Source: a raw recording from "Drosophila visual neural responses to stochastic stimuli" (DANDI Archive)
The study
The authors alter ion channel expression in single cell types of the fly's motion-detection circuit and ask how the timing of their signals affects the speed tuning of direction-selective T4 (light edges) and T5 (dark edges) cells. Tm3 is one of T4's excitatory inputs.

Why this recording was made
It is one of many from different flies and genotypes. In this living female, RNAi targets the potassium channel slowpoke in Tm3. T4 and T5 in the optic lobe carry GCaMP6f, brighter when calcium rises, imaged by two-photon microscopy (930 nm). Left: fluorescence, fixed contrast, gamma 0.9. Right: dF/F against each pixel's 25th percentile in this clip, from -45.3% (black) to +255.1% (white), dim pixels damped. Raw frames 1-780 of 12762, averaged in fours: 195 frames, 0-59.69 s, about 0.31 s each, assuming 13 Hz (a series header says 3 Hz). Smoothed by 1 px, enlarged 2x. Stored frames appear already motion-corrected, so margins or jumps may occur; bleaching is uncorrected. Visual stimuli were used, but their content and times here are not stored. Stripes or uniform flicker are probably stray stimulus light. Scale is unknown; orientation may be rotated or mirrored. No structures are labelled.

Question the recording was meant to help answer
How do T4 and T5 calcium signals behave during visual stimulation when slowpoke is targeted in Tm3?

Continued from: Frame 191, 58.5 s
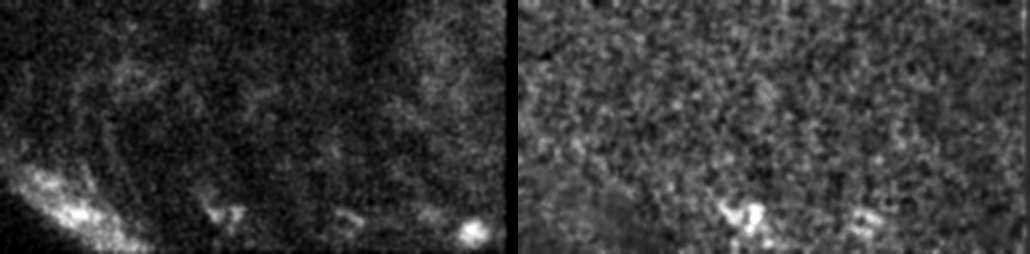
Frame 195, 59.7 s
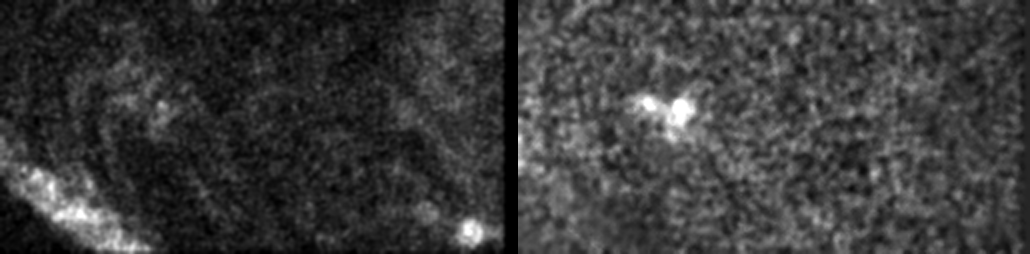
The T4 and/or T5 cells turn the 58.5 s response into a clear sweep that repeats the first one. The lower-margin cluster peaks at 58.8 s, when a thin neurite extending up the path also shows calcium, and is quiet by 59.1 s as an oblique row rises farther along. Calcium then concentrates in a compact cluster at 59.4 s and in two groups near the curved fibres at 59.7 s, with matching GCaMP6f clumps. Each main site is active for only one to two frames, so drive probably passes between neighbouring cells as an edge crosses their receptive fields.

The steps follow the first sweep's timing almost exactly, 48 s, or two light-dark cycles, later. This supports direction reversing each cycle, and the high background again favours a light edge and T4. The clip ends before the sweep can reach the upper margin. The response looks reproducible in this fly, but whether slowpoke loss in Tm3 alters its speed tuning needs known stimulus speeds and control flies.

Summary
T4 and T5 cells compute the direction of moving light and dark edges from differently timed inputs. Tm3 helps drive T4, so losing slowpoke there could retime T4's light signal. Neighbouring cells view neighbouring points in space, so a moving edge should activate them in sequence.

The display probably brightened from about 8, 32 and 56 s and darkened from about 20 and 44.5 s, a 24 s cycle read from stray light. The dense band brightened at each light onset, its upper end following later. Sparse processes gave brief, ordered responses. The first sweep ran from the lower to the upper margin (10.5-12.9 s), and the third ran back (32.9-35.7 s). Both accompanied rising background, so light edges and T4 are likely. The second (22.5-26.8 s) and fourth (45.5 to about 52 s) accompanied falling background and lasted longer, making dark edges and T5 plausible. At 58.5-59.7 s the first sweep's opening steps recurred 48 s later. Direction therefore probably reversed every cycle. Slight plane shifts accompanied some changes.

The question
Partly. In this slowpoke-targeted fly, T4 and/or T5 processes still respond to what is probably edge motion. Calcium passes between neighbouring sites, most active for one to two frames, in one direction at 10.5-12.9 s and the opposite at 32.9-35.7 s (34.2 s shown). The restart at 58.5-59.7 s suggests reproducibility. Some sites separate by polarity: a central terminal answered both darkenings and no brightening (25.2 and 48.3 s shown), while the band's upper end answered only brightening.

The movie does not show whether slowpoke loss in Tm3 changes timing or speed tuning. It has no control fly or stimulus record, no label separating T4 from T5, and averaging blurs fast kinetics. Recordings from other flies, including an Mi1-driver control, also show strong responses near 12 and 34 s, so such responses are not peculiar to slowpoke loss. Direction selectivity of individual cells is unresolved.

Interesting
First, responses during falling background lasted over 4 s, against 2.4-2.8 s during rising background. Most sites were brief in both; a few sustained sites account for much of the difference. The background also fell somewhat more slowly than it rose (about 6.5 against 5 s), so slower dark edges may contribute. A sustained dark response occurs in the Mi1-driver control too, so slowpoke loss is not required. I am fairly sure of the difference, unsure of its cause. Matched light and dark edges at known speeds, in T4-only and T5-only lines with controls, would test this.

Second, the same central terminal stayed raised for about 3 s (23.1-26.2 s) and 4 s (47.1-51.1 s), 24 s apart. It may be a T5 terminal receiving repeated drive, or one that clears calcium slowly. Confidence is good for the repeat, moderate for its identity. Volumetric imaging with single-direction edges, and a voltage indicator, could separate these.

Third, the dense band rose about 25-50% at every light onset, less during the second darkening, and its upper end peaked with the light sweeps (12.3 and about 34 s). It may be a layer of T4 dendrites: in the Mi1-driver control, a similar band with fibres leaving it carries waves of activity mainly during brightening. I am fairly sure it brightens with the stimulus, less sure how much a depth shift adds, and unsure of its identity. Anatomical co-labelling and a calcium-insensitive marker would help.

